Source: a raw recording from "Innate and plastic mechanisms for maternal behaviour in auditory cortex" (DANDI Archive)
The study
The authors image calcium in excitatory or inhibitory neurons of the auditory cortex of female mice while playing tones, pup distress calls and calls morphed in tempo. They ask how much cortical sensitivity to pup calls is innate, and how experience with pups and oxytocin shape it.

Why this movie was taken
It belongs to a set from virgin females co-housed with a mother and litter. During co-housing, slowed calls were played while oxytocin neurons were inhibited with halorhodopsin; imaging was done 24 h after the first pup retrieval. In vivo two-photon imaging of synapsin-driven GCaMP6f in neurons; a cell brightens as calcium rises with firing. Pup calls with changed intervals between syllables were played during the recording, but sound times are not stored, so no brightening can be tied to a particular call. One grey panel, 232 frames about 0.26 s apart, 0 to 59.14 s, from raw frames 874-1107 of 1620. A 3-frame running mean (0.8 s) and slight spatial smoothing blur fast events. Contrast is fixed; motion and bleaching are uncorrected. Scale not recorded; the picture may be rotated or mirrored.

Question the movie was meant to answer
Do neurons in this field change their calcium signal while tempo-morphed pup calls are played, and if so, which ones and when?

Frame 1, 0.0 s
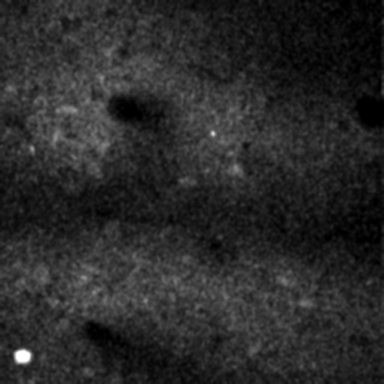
This is the auditory cortex of a virgin female mouse, probably awake though the record does not say so. Excitatory and inhibitory neurons may all carry GCaMP6f, because synapsin drives it in neurons generally. When a neuron fires, calcium enters through voltage-gated channels, binds the sensor and brightens the cell. In population imaging of other cortex most single spikes go undetected (PMC8060029), so the signal here reports bursts best. The experiment asks which of these neurons respond to pup calls whose syllable spacing has been altered, in an animal that lived with a mother and litter while its oxytocin neurons were silenced during slowed calls.

Neuropil, the mesh of dendrites and axons, gives a diffuse low glow, and only a few faint rounded somata and one tiny bright speck stand out from it. A single frame cannot show whether that glow is a resting or a raised level. Blood vessels carry no sensor and probably account for the dark oval gaps and the broad dim band, where a vessel above would absorb light. One small body near the field's edge is saturated; it could be a very active cell, but an overfilled, unhealthy neuron or autofluorescent material is as likely. Whether it fluctuates will help decide.

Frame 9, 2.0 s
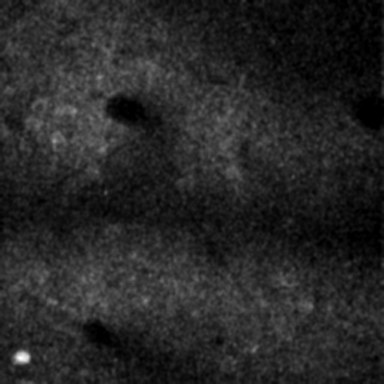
The shared neuropil signal sinks over these two seconds, by roughly 7 to 10% across most of the tissue, as if a mild bout of network activity were ending. No soma shows a clear burst. The cortex also shifts slightly: the dark vessel profiles alter their outlines and move a little, and a small dark gap below the broad band fades. Calcium could not do that, so part of the neuropil change may come from sampling a different slice of tissue.

On the left, near the vessel, a few somata become visible as thin rings by 1.8 to 2.0 s. GCaMP6f normally stays out of the nucleus, so a ring means the focal plane now cuts through the middle of a cell. A modest calcium rise there cannot be excluded. Two bright specks, perhaps boutons or pieces of neurite, disappear within the first second; a brief calcium event ending and a small shift would look the same in structures this small.

The saturated body shrinks and dims gradually. The tissue is moving, so this fluctuation alone does not show that it is an active neuron.

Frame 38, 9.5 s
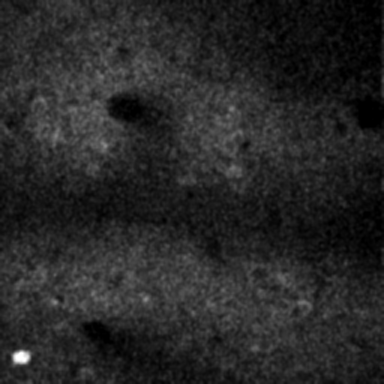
The cortex rocks through the focal plane, and only one brief flash stands out from that movement. A small soma or process above the upper vessel brightens from 2.3 s, peaks at 2.8 s and is nearly back down by 3.3 s, while its surroundings stay steady. That time course suits GCaMP6f after a short burst, although refocusing of so small a structure cannot be excluded.

The other candidate is a ring-shaped soma at the lower border of the broad dark band. It stands out at 4.6 s and is lost by 5.6 s. Yet two fainter somata nearer the lower vessel become clearer with it, just as the saturated body dims and the whole field shifts. A shared change of depth explains this more simply, though firing by the border cell remains possible.

The saturated body swells by 3.3 s, dims at 4.6 s and recovers, so some of the movement looks back-and-forth, probably from breathing or posture. On the right of the lower tissue, one soma changes from a filled patch to a partial ring, consistent with a different slice through it. Diffuse neuropil signal shows no sustained rise, giving no sign of widespread, synchronous activity.

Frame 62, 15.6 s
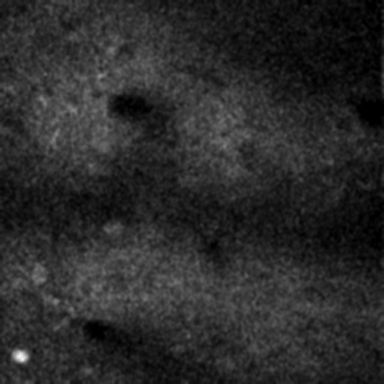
The cortex begins to move again after a quiet stretch, and its neuropil brightens with the movement. Up to about 14 s the cells and the mesh around them hold a nearly steady, low calcium signal. From 14.6 s the neuropil climbs in every part of the field, reaching roughly 7 to 12% above its resting level by 15.6 s, while the vessel interiors stay dark. Gathering activity in many axons and dendrites would do this, and in other mice spontaneous twitches accompany changed firing in auditory cortex (PMC13326863). A depth change could contribute.

By 15.6 s two somata stand out below the broad dark band, one at its border and one farther left. Both were already faintly visible at 12.5 s, so neither appears from nothing. Short neurite-like pieces emerge beside the lower vessel and near the upper one, while the ring-shaped soma in the right of the lower tissue is lost and the saturated body, shrinking since 10.5 s, is at its smallest. The border soma is probably the cell seen at 4.6 s, again clear as the saturated body dims, which favours a recurring depth shift for that cell. The left soma brightens more than the neuropil around it and may be firing.

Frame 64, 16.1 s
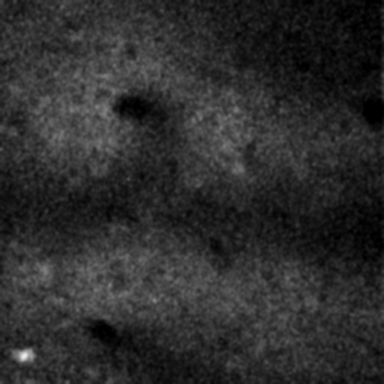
The cortex lurches sideways within half a second while the neuropil signal peaks at roughly 8 to 17% above rest across the field, so movement and widespread neural activity probably coincide. A twitch or postural adjustment is the likely driver, and in other mice such twitches come with arousal signals that reach auditory cortex (PMC13326863). Both dark vessel profiles and the saturated body shift the same way. The body stretches sideways, which is probably movement smeared by the frame averaging rather than a change in the cell.

The border soma weakens by 15.9 s and is lost by 16.1 s, together with the neurite-like pieces beside both vessels. GCaMP6f could decay nearly that fast after a brief burst, but small dark gaps, probably capillaries or unlabelled cells, sharpen at the same moment, and calcium would not produce those. The left soma goes on brightening even as it blurs, which keeps it a candidate for firing. A small bright spot emerges beside one of the new gaps, below and to the right of the upper vessel, and is most simply another cell entering focus.

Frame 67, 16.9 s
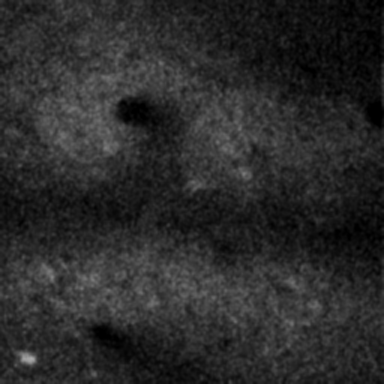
The cortex continues to move, and the neuropil signal eases from its first peak but stays 5 to 11% above rest, so the raised network activity has not ended. Both vessel profiles and the saturated body drift together by a further small amount. The upper vessel's profile broadens, while the small gaps above it and at the lower border of the broad dark band fade, changes that calcium cannot produce.

The left soma is compact and brightest at 16.4 s, broadens by 16.6 s and looks like a patchy partial ring at 16.9 s. It falls faster than the surrounding neuropil, over about a second, as GCaMP6f could after a short burst; the change of shape shows that a different cut through the cell also contributes. On the right of the lower tissue, two faint somata emerge, one perhaps the ring-shaped cell lost by 15.6 s. Another patch emerges just above the broad band. The saturated body dims strongly, probably in part as it leaves focus.

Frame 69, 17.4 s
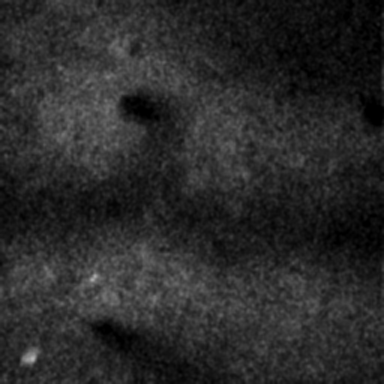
The cortex reaches the far end of its sideways excursion and starts back, and many of its cells blur. Both vessel profiles and the saturated body drift together, mostly by 17.2 s. A small dark gap above the upper vessel, one of those lost by 16.9 s, is sharp again at 17.4 s, with a faint, probably cellular patch beside it. Meanwhile two patches at the upper border of the broad band fade stepwise, as do the left soma and the two somata in the right of the lower tissue. Movement during each averaged frame would blur them all, and a change of slice or falling calcium could add to it. The neuropil signal is uneven, back near rest right of the upper vessel and still about a tenth above rest in the lower tissue.

The one structure that brightens against this trend is a compact spot above the lower vessel, distinct by 17.2 s and still present at 17.4 s. It is smaller than the somata, so it is perhaps a bouton or a dendrite cut crosswise. A local calcium rise is plausible, but structures this small also change a good deal with depth shifts of a few micrometres (PMC7318612).

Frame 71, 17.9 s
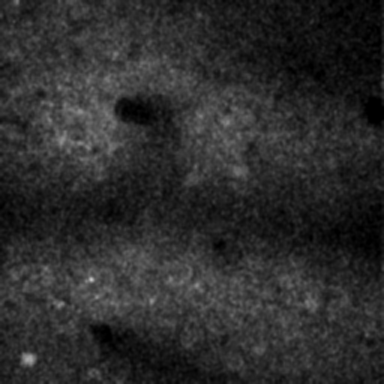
The cortex slows after its lurch while its neuropil signal begins to climb again, to about 10 to 15% above rest everywhere by 17.9 s, so a second wave of activity seems to be starting. Less smear in the averaged frames also makes cells easier to resolve. Several faint ring-shaped somata stand out together, beside the lower vessel and in the tissue above it, with dark nuclei that fit GCaMP6f kept out of the nucleus. Small dark gaps sharpen too, including the one at the lower border of the broad band, whereas the gap above the upper vessel fades, so some depth change accompanies the steadier tissue.

The two patches at the upper border of the band and a soma in the right of the lower tissue reappear. The saturated body also becomes rounder. The compact spot above the lower vessel shrinks from a short streak to a point but keeps its signal, suggesting a small neurite or bouton. With the whole neuropil rising, a calcium contribution there is plausible but not separable from focus.

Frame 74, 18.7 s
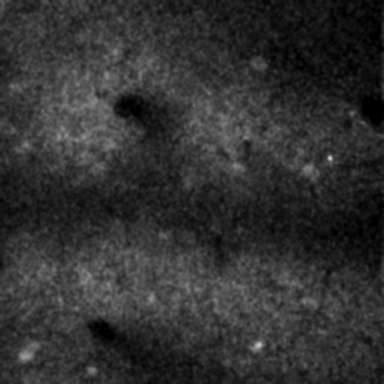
A wave of calcium signal spreads through the whole field, the broadest sign of network activity so far. Within half a second the neuropil rises to roughly 22 to 27% above rest in every region, while the vessel interiors stay dark. Several separate structures brighten in step with it from 18.4 s: a compact patch right of the lower vessel, a soma at the right and a bright speck beside it, perhaps a neurite, and a soma farther above them. The tissue is still moving after its lurch, so the likeliest reading is many neurons and axons firing together with a movement or arousal signal, or with a sound whose time is unknown.

Depth also changes and must contribute. The upper vessel narrows into a curved profile, the round gap at the lower border of the broad band becomes a faint streak, and a new gap sharpens right of the upper vessel, none of which calcium could cause. The ring-shaped somata beside the lower vessel fade, and the one below it turns from a ring into a compact patch. The formerly saturated body gains a dimmer neighbour, possibly a second cell or another part of the same one.

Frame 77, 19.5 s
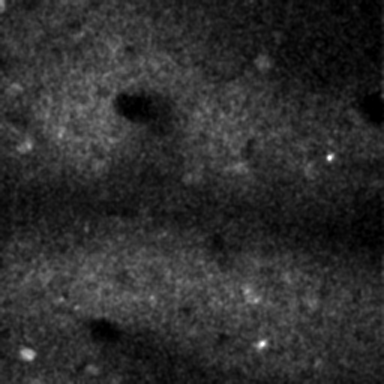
The network event peaks and begins to subside. Neuropil reaches about 24 to 29% above rest through most of the field at 18.9 s, then falls to roughly 8 to 16% by 19.5 s, a pace that fits calcium clearing after a brief shared burst. At least six separate structures crest within about half a second of that peak: the soma at the right and the bright speck beside it, the patch right of the lower vessel, a patchy ring above that patch, the soma above the right-hand group, and a soma at the far left above the broad band. Such scattered, near-simultaneous brightening points to recruitment of many cells, by movement-related arousal or by sound, which cannot be told apart here.

A new focal plane still accounts for part of this. The upper vessel widens from a curved profile to a broad oval and small dark gaps sharpen right of the lower vessel from 18.9 s. The patch right of the lower vessel ends as a compact, elongated spot, perhaps a neurite. The dimmer neighbour of the formerly saturated body is gone by 18.9 s, so it was probably another part of that body.

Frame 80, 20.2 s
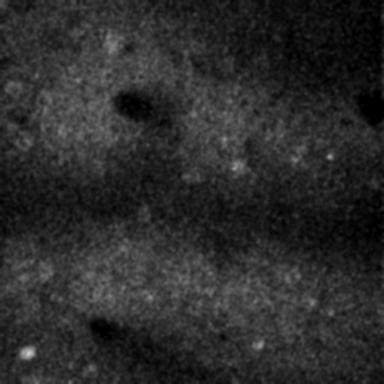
The shared activity dies away, and the cells that lit with it lose signal together. Neuropil has settled to about 10% above rest by 20.2 s. The spot right of the lower vessel dims stepwise from 19.7 s and is a weak, smaller patch by 20.2 s, a rise and fall of under two seconds that suits GCaMP6f after a short burst. The partial ring above it blurs into the neuropil, and the soma at the right, the one above it and the bright speck dim over the same second. Common decay after a common input explains this well, although the gap at the lower border of the broad band dissolves at the same time and shows that the slice is changing too.

Other cells appear as these fade. A soma above the upper vessel emerges at 19.7 s and persists, later with a small gap beside it, and faint somata emerge at the far left below the band. The filled soma left of the upper vessel becomes a ring, as expected when the plane reaches its nucleus.

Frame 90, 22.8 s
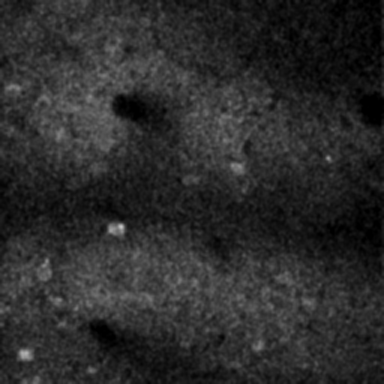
One neuron now fires strongly enough to stand out from a network that is still mildly active. At the lower border of the broad dark band, a soma emerges faintly at 20.7 s, brightens between 21.0 and 21.8 s and stays bright to 22.8 s, while both large vessels change only modestly. Repeated spiking could sustain calcium this way. Neuropil makes a smaller bump at 21.5 s, about 8 to 14% above rest across the field, and remains raised at 22.8 s, so this cell joins a broader state rather than acting alone. The cell is probably the border soma seen at 4.6 and 15.6 s, and the gap at the band's border also returns from 21.0 s, so refocusing may contribute to the rise.

Farther left, a faint soma resolves into a ring with a small process. A bright point on it at 22.0 to 22.3 s weakens by 22.8 s, perhaps a dendrite crossing the plane. The bright speck at the right brightens a second time, peaking near 20.7 s, and drops by 21.5 s.

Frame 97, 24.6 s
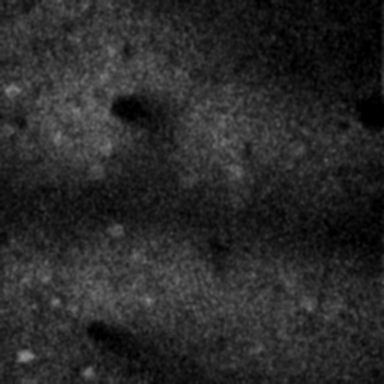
The border soma loses most of its signal within about a second and a half, and falling calcium after a bout of spiking is the best explanation. It stays bright to 23.3 s, drops by 23.6 s and is a weak patch by 24.6 s. A ring-like outline in nearly the same place remains while it dims, and the gap at the band's border stays dark. The formerly saturated body does not recover in return, so a shared depth shift of the kind suspected earlier does not account for it. GCaMP6f could clear at about this rate.

The network calms as well. Neuropil, still about 10% above rest at 24.1 s, falls to within a few percent of rest by 24.6 s, as a further small shift brings the tissue nearly back to where it lay before the lurch. Depth contributes elsewhere, since small gaps open at the far left and above the upper vessel by 24.1 s. The soma above the band spreads from a compact spot into a diffuse patch, the ringed cell with a process at the left breaks up, and the bright speck at the right fades by 24.1 s.

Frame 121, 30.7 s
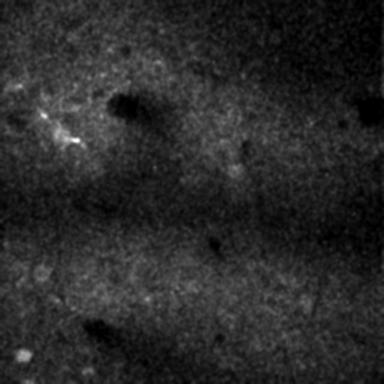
A neuron left of the upper vessel probably undergoes a strong calcium rise in its dendrites. Between 30.0 and 30.7 s, a branch-like structure becomes far brighter than the neuropil: a separate bright bead, then a broader patch tapering into an intense short segment, rising together. Only faint texture occupies this region through 28.7 s, apart from a thin process at 26.6 s; a small bright point near it at about 29.2 to 29.7 s may be the first sign. Back-propagating spikes or a local dendritic spike could open calcium channels along such a branch, but these frames cannot distinguish them. The rest of the field changes little during the rise, which favours calcium over refocusing, though the gap at the band's border sharpens and another opens right of the lower vessel.

Earlier, a compact point just left of the upper vessel flares at 25.1 s, peaks at 25.6 s and fades by 27 s, perhaps a bouton or a dendrite cut crosswise. The border soma is gone by 25.6 s, consistent with calcium clearing. Neuropil outside the branch changes by only a few percent, so any activation is local.

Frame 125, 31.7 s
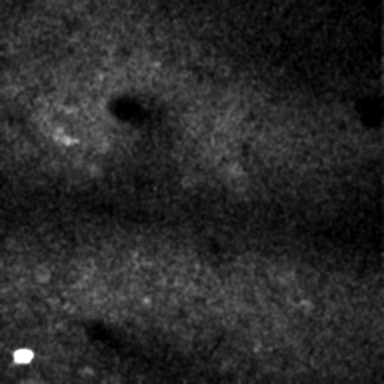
The body near the edge jumps back to saturation, and a calcium rise in a living neuron is the best explanation. It brightens more than twofold between 30.7 and 31.5 s, while a soma close by, the lower vessel and the fine pattern of the surrounding tissue stay nearly unchanged. A depth shift large enough to do that should have altered those neighbours. So abrupt a step suits a burst of spiking in a cell loaded with sensor.

The bright branch left of the upper vessel meanwhile loses part of its signal. Its isolated bead is almost gone by 31.5 s and its intense segment dims stepwise, while the broader patch persists to 31.7 s. Thin dendrites clear calcium quickly, so uneven loss along the branch suits a dendritic event, and a slanted process leaving focus could also look this way. The gap right of the lower vessel fades and the ringed soma at the left fills in slightly, so small depth changes are not excluded. Neuropil stays close to rest, so these events belong to individual cells.

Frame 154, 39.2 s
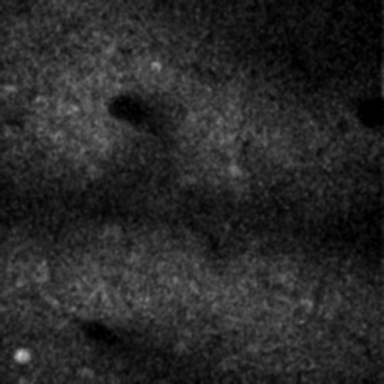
The neuron near the edge slowly loses calcium after its sudden rise, and the rest of the cortex is quiet. It falls from saturation to a moderately bright profile over about six seconds, fast until 33.5 s and slower afterward, with a brief rebound near 35.3 s. That decline is long for GCaMP6f after one burst, so continued firing or slow calcium handling in an overfilled cell is likely. Neighbouring tissue keeps its pattern, so defocus alone is a poor explanation.

The branch left of the upper vessel keeps a short bright remnant at 33.0 s and a faint streak at 34.3 s, then merges with the neuropil by about 35 s. Repeated spiking could prolong such a tail, and a process leaving focus remains possible.

A small spot above the upper vessel brightens twice, near 36.9 and 39.2 s, in the place where one flashed at 2.8 s, so a small soma or process there may be firing intermittently. By 39.2 s fine processes appear above the lower vessel and ringed somata sharpen at the left and in the right of the lower tissue, which suggests a slightly different slice. Neuropil varies by only a few percent, giving no sign of a population response.

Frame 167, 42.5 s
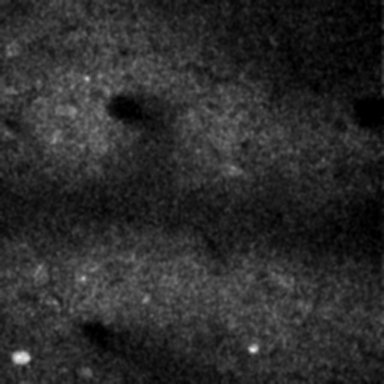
Network activity begins to build again, this time with little sideways movement. From about 41.2 s the neuropil rises across the field, reaching roughly 6 to 14% above rest by 41.7 s and holding near there, so many axons and dendrites probably carry more calcium. A movement-related arousal signal or a sound could drive it.

Small neurites light up on this background. Compact bright points, perhaps boutons or dendrites cut crosswise, emerge one after another: one above the lower vessel by 40.2 s, which persists, and one just left of the upper vessel that climbs between 40.5 and 42 s, where a similar point flared at 25.6 s. Another, up and left of the lower vessel, lies where a spot lit during the earlier lurch; it rises at 41.5 s, peaks at 42.0 s and weakens by 42.5 s, a time course that suits a brief local calcium rise. A larger spot right of the lower vessel grows from about 41 s and is bright by 42.5 s, at the site that lit in the 19 s event. Return of the same sites during raised neuropil favours recurring activity.

Refocusing still contributes, since the gap at the band's border changes shape. The neuron near the edge partly regains brightness.

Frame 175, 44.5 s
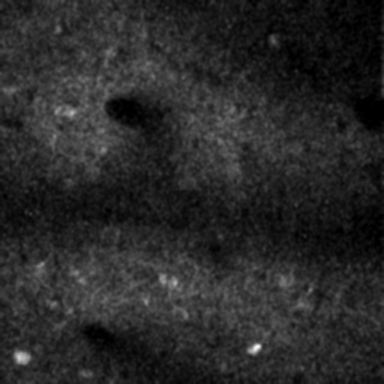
Two neurons fire at nearly the same moment, at the crest of a field-wide rise in neuropil. The left soma below the broad band and a ring-shaped soma above and right of the lower vessel both brighten by 42.8 s and peak near 43.3 s, just as the neuropil reaches roughly 7 to 16% above rest. The ringed cell then dims quickly while keeping its outline and dark nucleus, as expected if calcium clears from the cytoplasm without much change of slice. Sideways movement is small throughout. Shared input, from arousal or sound, could recruit the pair together with many unseen fibres, but a link to a call cannot be tested.

The left soma falls a little more slowly. A thin process, probably a dendrite, extends from its bright tip by 43.8 s. Two adjacent patches between these cells crest a second later, near 44.2 s, and the spot right of the lower vessel goes on rising, so recruitment is staggered rather than perfectly synchronous. A small soma high in the dim region right of the upper vessel begins to brighten. By 44.5 s the neuropil is most of the way back to rest. A late shift, as the gap at the band's border shrinks and the upper vessel broadens, adds some refocusing.

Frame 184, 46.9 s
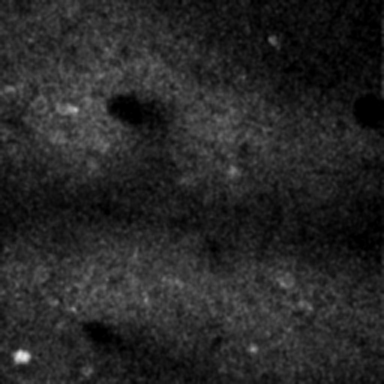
The network event fades and calcium falls in several neurons of the lower tissue. Neuropil is back near rest by 45.1 s apart from a small bump near 46 s. The two adjacent patches lose most of their signal by 45.1 s. A faint ring spans their position at 46.1 s, which favours opposite sides of one soma with a dark nucleus. The left soma loses its bright tip over the same half second and remains as a dim, patchy ring.

The spot right of the lower vessel outlasts them, holding until 45.3 s and then fading to a weak point by 46.9 s. Calcium decay could look like this, but a gap opens beside it from 45.1 s and the gap at the band's border lengthens, so refocusing may contribute. The neuron near the edge brightens again to about 45.6 s.

Two cells of the upper tissue follow a slower course: the small soma in the dim region right of the upper vessel and an elongated soma left of that vessel both strengthen to about 46.3 s, through sustained firing or a slow drift in depth. One tiny point, high above the upper vessel and to its left, peaks at 46.1 s and is gone by 46.9 s, perhaps a bouton's brief calcium rise.

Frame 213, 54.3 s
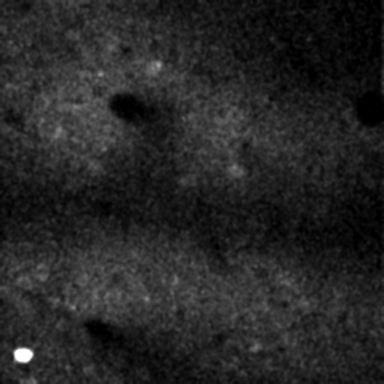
The neuron near the edge fires strongly, the clearest single-cell event of the recording. Between 49.2 and 50.2 s it climbs to saturation and several thin processes appear radiating from it, most visible at 50.2 to 51.5 s. The rest of the field hardly changes in those seconds and the neuropil stays near rest, so calcium flooding a soma and its dendrites explains this far better than refocusing. The radiating processes show that it is a neuron and not debris. It stays saturated to 54.3 s, so the cell keeps firing or clears calcium slowly.

The branch left of the upper vessel lights again with its bead and tapering segment, growing from 48.1 s, peaking near 50.4 s and fading by 53 s. Repetition of the same shape in a steady field favours recurrent dendritic calcium entry, though a process crossing focus is possible. A point above the lower vessel flares at 50.2 s, peaks at 50.9 s and is gone by about 53.5 s, perhaps a bouton or dendrite.

The spot right of the lower vessel flares once more, peaking near 47.6 s. The elongated soma and the small soma right of the upper vessel decline over the later seconds. A compact patch above the upper vessel brightens by 54.3 s.

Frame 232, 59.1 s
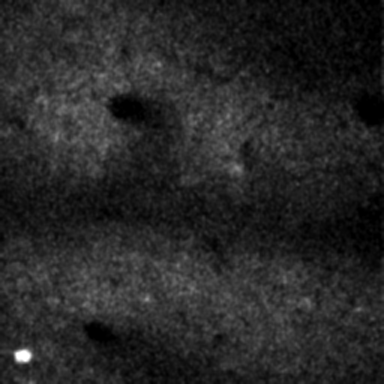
Neurons fire only sparsely in these last five seconds. A soma right of the upper vessel, just above the broad band, brightens from 55.6 s, peaks at 56.3 s and is nearly back by 57.1 s, a course that suits a short burst. It coincides with some movement, since the lower vessel blurs at 55.8 s, so refocusing cannot be ruled out. A tiny point at the far right of the lower tissue also flares near 58.6 s.

The neuron near the edge dims to 55.6 s, regrows by 56.8 s and fades again to 59.1 s, and the left soma below the broad band weakly follows the first swing. This shared rhythm points at least partly to movement. The patch above the upper vessel weakens by 55.0 s, about a second after its peak, as a brief calcium transient would. The point above the lower vessel persists, suggesting a stable neurite or bouton. Neuropil stays within about 5% of rest.

Across the recording, the strongest signs of firing are the edge neuron's steps near 31 and 50 s, the paired somata near 43 s within a neuropil rise, the many-cell event near 19 s and the border soma at 21 to 24 s. None can be linked to a pup call.

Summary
GCaMP6f in auditory cortex neurons brightens when spikes let calcium in, and dims as calcium is cleared. Here two field-wide neuropil rises stand out. The first began at 14.6 s with a sideways lurch, probably a twitch, peaked about 25% above rest at 18.9 s together with at least six scattered somata and processes, and ended by 24.6 s. The second, from 41 to 45 s, reached about 10 to 15% through most of the field with little movement, and several cells lit in turn. Vessel interiors stayed dark, so sensor-bearing tissue changed. The brain also shifted in depth, most during the lurch, so part of the first rise may be a change of slice.

Individual cells fired outside or within these episodes. A soma at the lower border of the dark band was bright from 21.0 to 23.3 s and faded by 24.6 s. Two lower-tissue somata peaked together near 43.3 s. The body near the edge stepped up near 31 and 50 s, the second time with radiating processes. A branch beside the upper vessel lit up near 30 s and 50 s. After about 26 s the tissue stayed close to its starting position sideways.

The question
This movie answers the question partly for calcium changes and not at all for pup calls. Neurons do change their signal, singly and in groups. The best candidates are the edge neuron (30.7 to 31.5 s and 49.2 to 50.2 s), which stepped up while its surroundings stayed still, and the left soma with the ringed soma above and right of the lower vessel (42.8 to 43.8 s), where the ringed cell dimmed while keeping its outline. The border soma (21.0 to 24.6 s) and the many-cell event (18.4 to 19.5 s) are next; movement makes them less certain. Sound times are missing, so neither a response nor a failure to respond can be assigned to any call or tempo.

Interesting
1. The neuropil rose twice across the whole field, with several cells in step. Movement-linked arousal could drive it, as twitches accompany changed auditory cortex firing in other mice (PMC13326863); a sound is equally possible. Another recording of this field in the same mouse shows a similar brief rise near 49 s, with some of the same sites lighting. Confidence is moderate to high that the rises are neural, low on the cause. A static red marker, body video and sound times would decide.

2. The branch left of the upper vessel brightened twice in a similar form, with a bead and a tapering segment. Recurrent dendritic calcium entry is likelier than a process crossing focus, because the field was steady both times. Confidence is moderate. Fast volumetric imaging with a calcium-insensitive label would separate the two.

3. The body near the edge is a neuron: processes radiated from it as it saturated. Its sudden rises and declines lasting seconds suggest strong firing in a cell overfilled with sensor; neurons whose nuclei fill with GCaMP can show abnormal calcium activity (PMC9699699). Confidence is high that it is a neuron, moderate that it is unhealthy. A z-stack and a check for nuclear GCaMP would test this.

